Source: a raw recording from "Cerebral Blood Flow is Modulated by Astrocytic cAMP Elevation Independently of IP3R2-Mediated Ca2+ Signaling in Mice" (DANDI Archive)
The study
Astrocytes wrap the brain's blood vessels. The authors put bPAC, a bacterial enzyme that makes cAMP under blue light, into mouse cortical astrocytes by AAV, and ask whether raising astrocyte cAMP changes vessel diameter and whether this needs calcium release through IP3R2.

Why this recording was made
It is one of several with a 25 ms blue pulse and a cAMP sensor, in a collection that also images astrocyte calcium or labelled plasma; it was not picked for what it shows. Male C57BL/6j mouse, 11 weeks, ketamine-xylazine; somatosensory cortex from above, one-photon macroscope (560 nm excitation). Left: Pink Flamindo in astrocytes, brighter when cAMP rises; vessels dark, single cells not resolved. Right: smoothed change from the first 18 s, mid-grey none, white +4%, black -4%. Blood volume, movement and bleaching also alter brightness; neither motion nor bleaching was corrected. Pulse expected at about 19 s, inferred from other recordings, not stored or clearly visible. 150 frames, 0.8 s apart (four 5 Hz frames averaged), 0 to 119.2 s, excerpted from a longer recording. Scale not recorded; view may be rotated or mirrored.

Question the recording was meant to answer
Does the astrocyte cAMP signal change after a 25 ms blue pulse, and if so when, where and in which direction?

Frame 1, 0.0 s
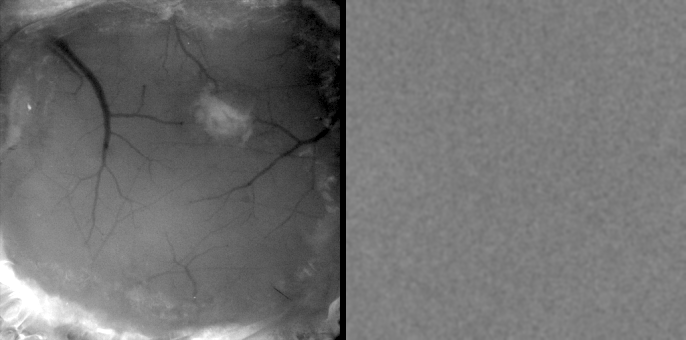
Cortical astrocytes are sitting at resting cAMP here, their level set by the balance between adenylyl cyclases that make it and phosphodiesterases that break it down. In the cortex, noradrenaline acting on β-adrenergic receptors is one known drive on those cyclases [PMC6981284]. Xylazine, an α2 agonist, should suppress noradrenaline release and lower that drive, but bPAC's small dark activity raises resting cAMP in some cells [PMC8522238], so whether rest is low or slightly raised here is unknown. Astrocyte endfeet wrap the arterioles, capillaries and venules, which places their signals right beside the smooth muscle and pericytes that set vessel diameter.

The experiment bypasses receptors: blue light should switch on bPAC, which makes cAMP inside the astrocytes and, in frog oocytes, loses its activity in the dark with a time constant of about 10 s [PMC8522238]. Pink Flamindo should then brighten as it binds cAMP.

The surface vessels branch and taper across the cortex, dark because haemoglobin absorbs the light, while the diffuse glow between them pools Pink Flamindo from many unresolved astrocytes with background fluorescence. The bright patch among the vessels could be dense expression near an injection site, or scarred or autofluorescent tissue; brightness alone does not mean high cAMP. The change map is nearly uniform, with only fine noise and no patch or vessel standing out, as expected for a frame inside its own baseline.

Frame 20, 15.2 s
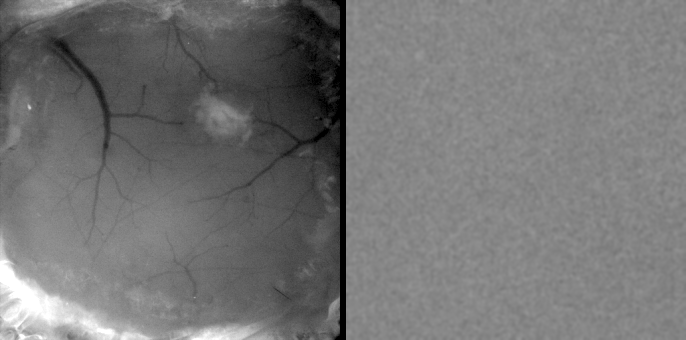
The astrocytes stay close to resting cAMP through this pre-pulse stretch, with synthesis and breakdown apparently in balance. Pink Flamindo sits about 0.1% below its pre-pulse mean until roughly 9 s and 0.1 to 0.2% above it from about 10 s. The shift favours neither the bright patch nor the tissue along the vessels, and the vessels keep the same calibre and branching at this resolution.

A drift this small and widespread need not be cAMP. The bright rim outside the cortex wanders by the same amount, so a change in lamp or detector output explains it better than blood volume or astrocytes changing in step. Bleaching alone would not produce the late rise.

The interval therefore sets a noise floor: a bPAC response should exceed this wander, or rise with a timing or spatial pattern that the wander lacks.

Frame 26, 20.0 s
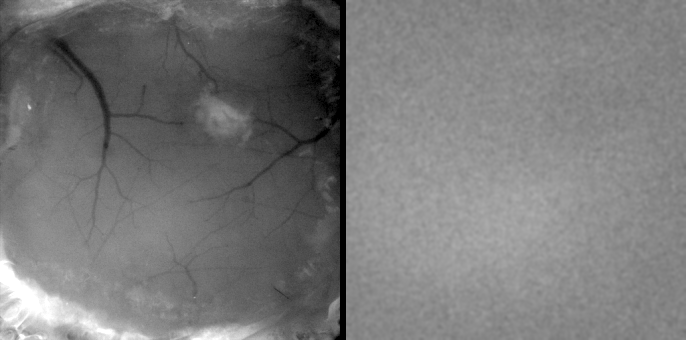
Astrocytes across the central cortex are probably starting to accumulate cAMP, as expected if the blue pulse has just switched on bPAC. Pink Flamindo stays near baseline to 18.4 s, then rises by about 0.5% at its centre at 19.2 s, already two to three times more than in the rest of the cortex, and by about 1% at 20.0 s in a broad, soft-edged area. This exceeds the earlier wander and has the spatial pattern the wander lacked: it is strongest between the distal branches of the large vessels and weak toward the window's edges. The bright patch starts as bright as the responding centre but gains only about 0.2%, so its baseline brightness did not predict a response.

The area could reflect where blue light, bPAC and sensor overlap best. Surface vessels show no clear calibre change and do not shape the signal, which makes a blood-volume origin less likely but not excluded. Leaked pulse light could also brighten tissue this quickly, as could direct photoactivation: the mApple-based sensor R-GECO1 is photoactivated by blue light, decaying with a half-time of about a second [PMC3586699]. Pink Flamindo is also built on mApple, but without bPAC it brightened little under blue light in HeLa cells [PMC5544736]. A continued climb over seconds would favour cAMP.

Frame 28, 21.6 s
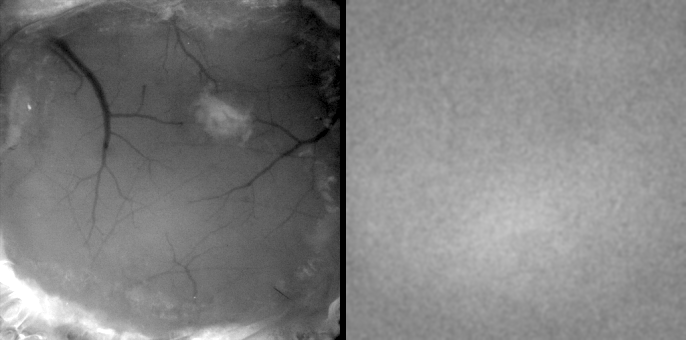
Astrocytes in the central cortex keep accumulating cAMP, most likely because bPAC goes on making it faster than phosphodiesterases clear it. Pink Flamindo climbs from about 1% at 20.0 s to roughly 1.7 to 1.9% at 21.6 s where it is strongest, between the distal branches of the large vessels, with a weaker rise around it. The same region brightens in place without a travelling front, which fits many astrocytes responding to light in parallel better than a signal passed from cell to cell.

The continued climb argues against leaked light, since a 25 ms pulse could brighten only one averaged frame. Direct photoactivation should jump and then fade, so it fits less well but is not excluded. Faint darker lines within the responding area follow small vessels, which brighten about 0.1% less than the tissue beside them. Vessel lumens hold no astrocytes, and their haemoglobin absorbs light, so a smaller rise there needs no change in blood volume; the vessels show no clear calibre change.

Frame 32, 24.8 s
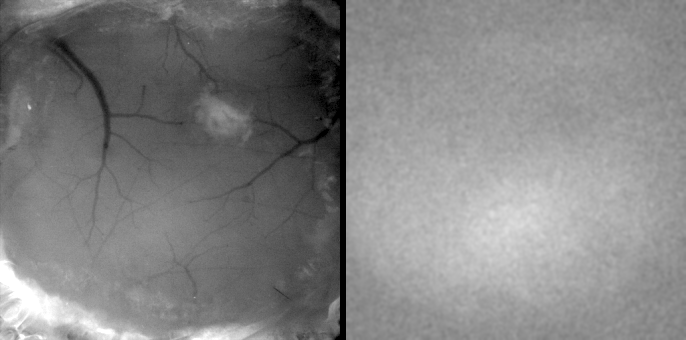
Astrocytes in the central cortex are still gaining cAMP, but more slowly, so synthesis is still ahead of breakdown by a shrinking margin. Pink Flamindo rises from roughly 1.8% to 2.5% at the centre over 3.2 s, after gaining about 0.8% in the previous 1.6 s. The slowing probably combines bPAC relaxing in the dark with phosphodiesterases working faster as their substrate builds up; in other cells, PKA also activates long forms of phosphodiesterase 4 [PMC4346272].

The peak stays in place while its surround brightens less, and the cortex around the bright patch gains only about 0.7%. Part of that also appears as a 0.3% rise on the rim outside the cortex, where scattered light or lamp output is likelier than cAMP. The pattern fits a graded light dose or bPAC expression; cAMP diffusing through astrocyte gap junctions could broaden the edges, but no advancing front shows it. Five seconds of rise further weakens direct photoactivation.

The faint darker lines along small vessels persist in proportion to the response around them, as expected where the lumen holds no sensor. Surface vessels show no clear calibre change.

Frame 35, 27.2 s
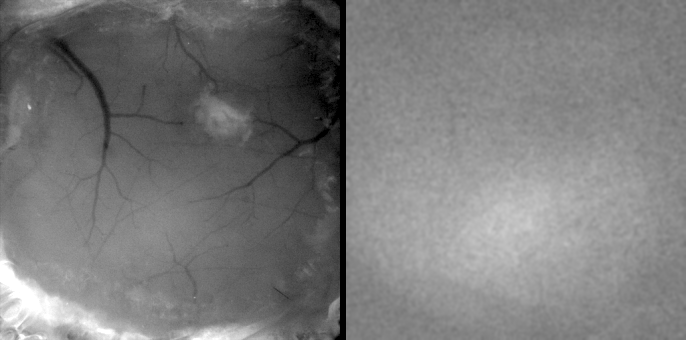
Astrocytes in the central cortex have probably stopped gaining net cAMP, with breakdown now matching bPAC's fading synthesis. Pink Flamindo holds near its peak until about 26.4 s, then slips from roughly 2.3% to 2% at 27.2 s.

That slip is mostly not a cAMP fall. The weakly responding cortex, including around the bright patch, dims by two or three tenths of a percent in the same step, and the rim outside the cortex by about a tenth, so the centre keeps its lead of about 1.6 to 1.7% over its surround from 23.2 to 27.2 s. cAMP clearance should be largest where most had accumulated; a shared loss fits better with lamp drift like that before the pulse, perhaps with some extra blood volume in the cortex, whose haemoglobin absorbs more light.

A faint dark trace lies over the large vessel trunk in the change map. It is darkest over the lumen, without one bright and one dark wall, so sideways movement explains it poorly. More blood in the vessel, early dilation or less sensor over it remain possible, but it is close to the noise and the trunk shows no clear calibre change. A lasting, sharpening trace along vessels would favour a vascular contribution.

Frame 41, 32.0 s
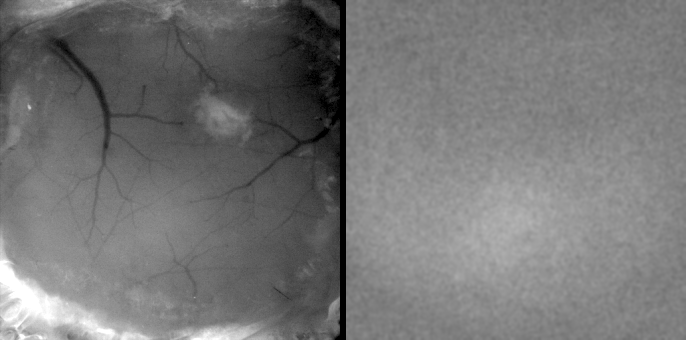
Astrocytes in the central cortex are now probably losing cAMP, as phosphodiesterases outpace what remains of bPAC's activity. Pink Flamindo holds near 2% at the centre until about 28.8 s, then falls to roughly 1.3% by 32.0 s. The surrounding cortex also dims, but by only about half to two thirds as much, so the centre's lead shrinks from about 1.6 to 1.2%. The earlier slip was mostly shared, whereas this larger loss where most cAMP had accumulated is what clearance predicts. The response fades in place without spreading outward, which gives no sign that gap junctions are carrying much cAMP into neighbouring astrocytes.

The shared part of the dimming still points to lamp drift or blood volume. A local rise in blood volume, perhaps driven by these astrocytes, could also hide cAMP that remains, because haemoglobin would absorb more light there. However, the faint trace over the large trunk has not sharpened and the vessels show no clear calibre change, so dilation is unproven.

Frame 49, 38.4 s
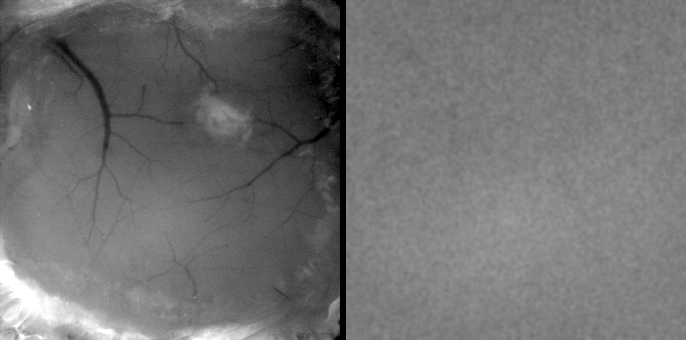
Astrocytes in the central cortex have probably cleared more than half of their extra cAMP. Pink Flamindo falls steadily from about 1.3% at 32.0 s to about 0.5% above baseline at 38.4 s. The centre still leads its surround by about 0.6%, over a third of its peak lead, so some cAMP probably remains there. The pace may be set by bPAC's own slow relaxation in the dark as much as by phosphodiesterases, because quick breakdown would make cAMP follow the fading enzyme. PKA's targets could stay phosphorylated after cAMP falls, so the end of the sensor signal need not end the cells' response.

The weakly responding cortex around the bright patch is back within its pre-pulse range, so it shows no clear undershoot.

The dark trace along the large trunk strengthens to about 0.2% for several frames, from 34.4 to 37.6 s, and weakens at 38.4 s. It strengthens while the sensor signal is falling, and darkens the lumen and both walls, so neither smaller sensor gain nor sideways movement explains it well. A brief rise in the trunk's blood content, or a slight focus change, could. The trunk's calibre does not measurably change, so dilation remains unproven.

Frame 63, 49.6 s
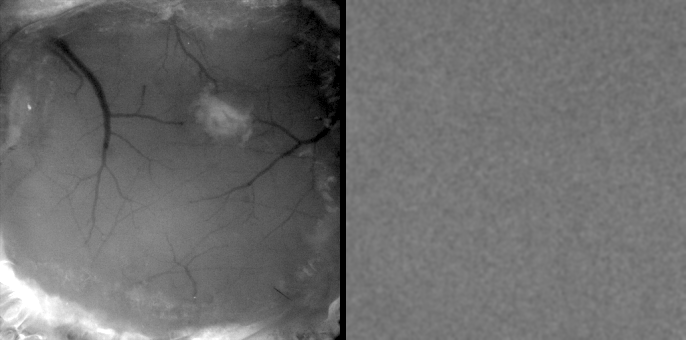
Central cortical astrocytes have probably returned close to resting cAMP, with bPAC's synthesis nearly spent and phosphodiesterases having cleared most of what the sensor could detect. The centre's Pink Flamindo lead over its surround shrinks from about 0.5% at 40.0 s to a quarter of a percent at 44 to 46 s and little more than 0.1% at 49.6 s, just above the noise. The detectable response has therefore lasted about 30 s, with a rise of about 5 s and a much slower decay. That decay is close to exponential with a time constant near 12 s, similar to the roughly 10 s over which bPAC loses activity in the dark in frog oocytes [PMC8522238], so the enzyme's relaxation may limit it. Pink Flamindo binds cAMP weakly in vitro (Kd about 7 µM) [PMC5544736], so a smaller elevation that still engages PKA could go unseen.

The whole cortex then wavers together by a few tenths of a percent and ends slightly below its pre-pulse level at 49.6 s. The rim outside the cortex is down by the same 0.3%, so lamp drift or bleaching explains this better than blood volume or astrocytes falling below resting cAMP. The vessels show no clear calibre change, and the trunk's dark trace has gone by the mid-40s, so sustained dilation remains unsupported at this resolution.

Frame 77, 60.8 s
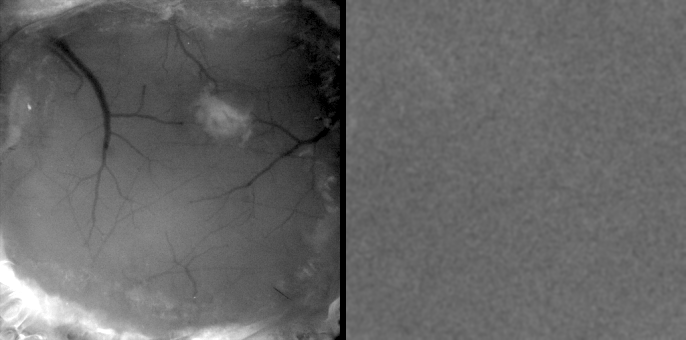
Astrocytes probably reach resting cAMP, with no second rise to suggest renewed bPAC synthesis: the last of the centre's Pink Flamindo lead disappears at about 51 s, some 32 s after it began. A slower process meanwhile dims the whole view. Pink Flamindo recovers slightly at 51.2 s, then sinks unevenly from about 0.3% below its pre-pulse level at 49.6 s to roughly 0.7% below at 60.8 s. Cortex that responded and cortex that barely did fall almost equally.

Phosphodiesterases left overactive by PKA could push cAMP below rest, but cortex that barely responded dims as much, and so do the bright rim and the dark margin at the window's edge. A loss shared even beyond the cortex fits falling lamp output or general bleaching far better than cAMP or blood volume.

Vessels show no clear calibre change. The large trunk carries a faint, slightly lighter trace around 60 s, opposite to the earlier dark one. It is centred on the lumen, so slightly less blood or a small focus change fits better than sustained dilation.

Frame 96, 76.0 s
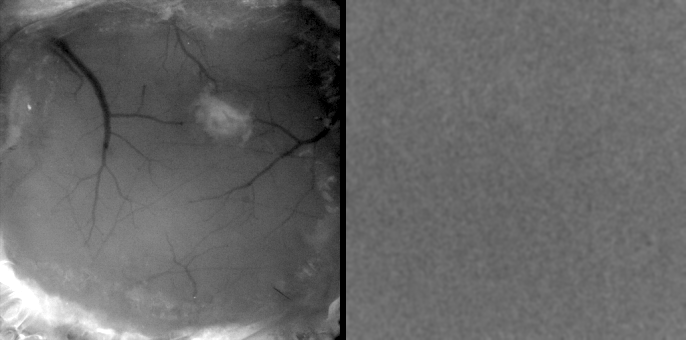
Astrocytes show no second cAMP rise, and the slow dimming of the view has largely levelled off. Pink Flamindo dips to about 0.85% below its pre-pulse level at 61.6 s, wavers by one or two tenths of a percent and ends about 0.6% below at 76.0 s. Steady bleaching at a constant rate should have kept lowering it, and the rim outside the cortex levels off too, so fluctuating lamp output probably contributes.

The central cortex is now on average about 0.1% dimmer than its surround, roughly where the response was strongest. Single frames barely show this, but it holds through the interval. A small rise in local blood volume, sensor lost to stronger central excitation, or cAMP held just below rest by phosphodiesterases could each leave such a deficit, and these data cannot separate them.

The large trunk's pale trace persists only as a difference of several hundredths of a percent, and vessels keep their calibre at this resolution, so no sustained diameter change is evident.

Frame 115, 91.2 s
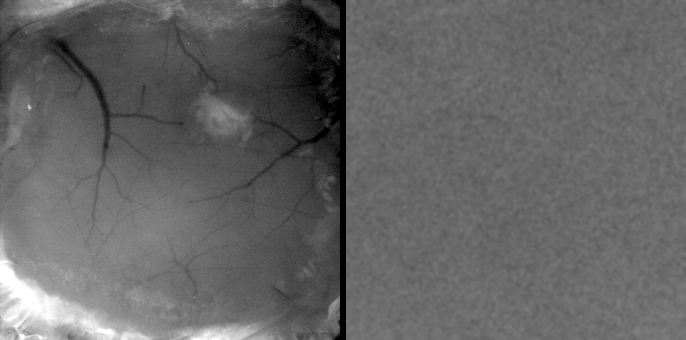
Astrocytes show no renewed cAMP rise, so the single pulse appears to have produced one transient that had ended by about 51 s. Pink Flamindo only wavers across the whole cortex, lifting slightly at 78.4 s, dipping by 86.4 s, partly recovering at 88.8 s and ending roughly 0.7% below its pre-pulse level at 91.2 s. These swings of a few tenths of a percent are shared by cortex that responded and cortex that barely did, and part of them by the rim outside it, so lamp fluctuation, perhaps with slow haemodynamics, explains them better than astrocytes changing cAMP in step.

The faint central deficit comes and goes in single frames, as at 86.4 and 91.2 s, but on average it stays just under 0.1% below the surround. Such persistence fits sensor bleached under stronger central excitation, though a lasting small rise in blood volume or cAMP held slightly below rest would look similar. Surface vessels show no clear calibre change, although capillary or small arteriole responses would not be resolved here.

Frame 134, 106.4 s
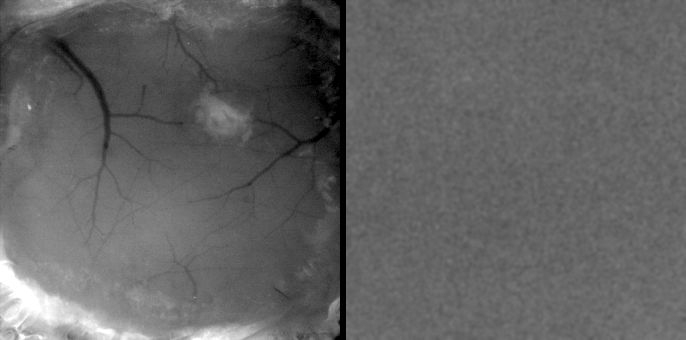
Astrocytes show no new cAMP rise, so almost a minute after the detectable transient ended there is still no sign of a delayed second phase or renewed bPAC synthesis. Pink Flamindo lifts by one or two tenths of a percent at 93.6 s, wavers, lifts again at 104.0 s, then dips to roughly 0.8% below its pre-pulse level by 106.4 s.

That last dip, about a quarter of a percent between two successive frames, is equal in cortex that responded, cortex that barely did, and the rim and dark margin outside it. The central response took over 10 s to fade, and neither cAMP nor blood volume should change tissue and rim alike, so a drop in lamp output fits best. The level is also only marginally below that at 60.8 s, which leaves little room for continuing bleaching unless something offsets it.

The faint central deficit persists on average at about 0.05%, although it is hard to see in single frames. Surface vessels keep their calibre at this resolution.

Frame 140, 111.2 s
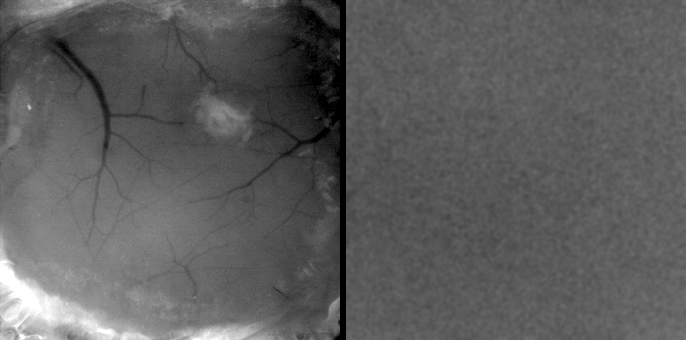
Astrocytes show no new cAMP rise, while the whole view dims to its lowest level so far. Pink Flamindo drops mainly within 1 to 2 s, from about 0.8% below its pre-pulse level at 106.4 s to 1.1% below at 108.0 s, recovers briefly at 108.8 s and ends close to 1.2% below at 111.2 s. Cortex that barely responded to the pulse dims too, and so do the rim and dark margin outside the cortex, by nearly the same amount, so a lamp step is far likelier than a synchronous fall below resting cAMP or a wave of blood volume. Steady bleaching would not arrive as a step.

The central cortex is darker than its surround by about 0.15% on average here, the largest deficit so far. It could reflect more sensor bleached where excitation or expression is strongest, or more local blood volume. Surface vessels show no clear calibre change at this resolution, so a late dilation is not supported.

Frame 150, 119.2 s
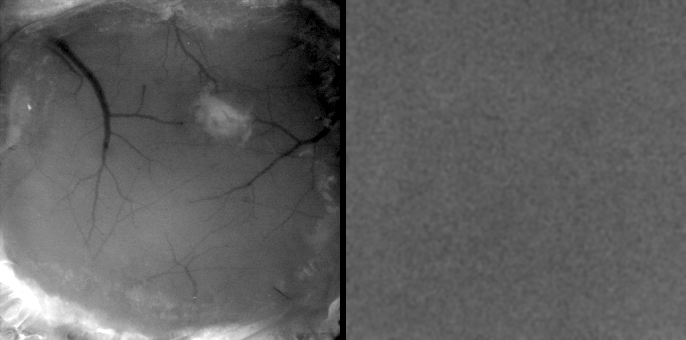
Astrocytes show no new cAMP rise before the recording ends, and the low level deepens only slightly, to about 1.2% below the pre-pulse level at 113.6 to 114.4 s. Pink Flamindo recovers slightly at 112.8 s, dips, then wavers to finish roughly 1.1% below. The shift is shared across the cortex and by the rim and dark margin outside it, so falling lamp output, perhaps over slow bleaching, remains likelier than blood volume or cAMP below rest. The central deficit stays at a little over 0.1% on average, even where single frames hide it.

A faint dark trace follows the side branch of the large trunk, recurring in many frames from 112.0 s and averaging about 0.1%. Slight movement, a small focus change or a little more blood could cause it, and the branch shows no clear calibre change.

Overall, the movie supports one increase in central astrocyte cAMP, beginning around 19 s, peaking near 25 s and undetectable from about 51 s. bPAC is the probable source, but without a stored pulse time or a control lacking bPAC, causation is inferred.

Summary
Astrocytes set their cAMP by balancing cyclase synthesis against phosphodiesterase breakdown. bPAC adds light-driven synthesis, and Pink Flamindo reports the result, mixed with changes in lamp output and blood absorption. From 0 to 18.4 s the cortex stayed near baseline, wandering by one or two tenths of a percent. Pink Flamindo rose by about 0.5% at 19.2 s and 1% at 20.0 s, mainly in central cortex between the distal vessel branches. It reached about 2.5% near 25 s, with a weaker rise around the centre. The climb probably reflects bPAC outlasting its brief pulse, and its slowing reflects bPAC relaxation plus growing breakdown. The signal fell to about 1.3% at 32.0 s and 0.5% at 38.4 s. The central lead shrank to a quarter of a percent by 44 s and was lost at about 51 s. The whole view then dimmed unevenly to roughly 1.1% below its pre-pulse level, partly in a step near 107 s. The rim outside the cortex dimmed equally, so lamp output or general bleaching is the likeliest cause. No second rise appeared. A faint dark trace crossed the large trunk, strongest at 34 to 38 s, but surface vessels kept their calibre at this resolution.

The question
Yes, the sensor signal changes, and upward. Central cortex stays flat to 18.4 s, rises from 19.2 s, peaks near 24.8 s, has mostly faded by 38.4 s and shows no lead after about 51 s, so cAMP most likely rose briefly in its astrocytes. Cortex around the bright patch responds weakly. A second recording from the same mouse and two from other mice also rise from 19.2 s in central cortex; a fourth shows no clear rise, only progressive dimming. The movie answers when, where and in which direction for the signal clearly, but only partly shows that bPAC-made cAMP caused it. The pulse time is inferred, there is no bPAC-free control, and reduced blood volume could also brighten tissue. Direct photoactivation of the sensor is less likely, since cultured cells with Pink Flamindo alone brightened little under blue light [PMC5544736]. The late shift below baseline (91.2 and 119.2 s) is shared across and beyond the cortex and is not good evidence of a cAMP fall.

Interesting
First, the response rose and faded in place, keeping the same spatial profile without a travelling front. Astrocytes may clear cAMP before gap junctions carry it far, though light scatter hides small spread. I am confident in the pattern and unsure of the cause. Two-photon imaging with a small light spot, with and without connexin 30/43, would test it.

Second, fluorescence rose over about 5 s but decayed roughly exponentially with a time constant near 12 s. bPAC itself loses activity in the dark over about 10 s in frog oocytes [PMC8522238], so its relaxation may set the decay, although phosphodiesterases or sensor unbinding could limit it too. The asymmetry is clear and repeats in the three other responding recordings, with time constants of 10 to 13 s. Faster-closing bPAC variants, phosphodiesterase inhibitors and measured sensor kinetics would separate these.

Third, the centre that had responded most ended about 0.1% dimmer than its surround, beyond the shared drift, from about 61 s onward. Bleached sensor, more local blood or cAMP slightly below rest could each do this, and confidence in any one is low. No-pulse and bPAC-free recordings, with simultaneous reflectance at a haemoglobin isosbestic wavelength, would distinguish them.

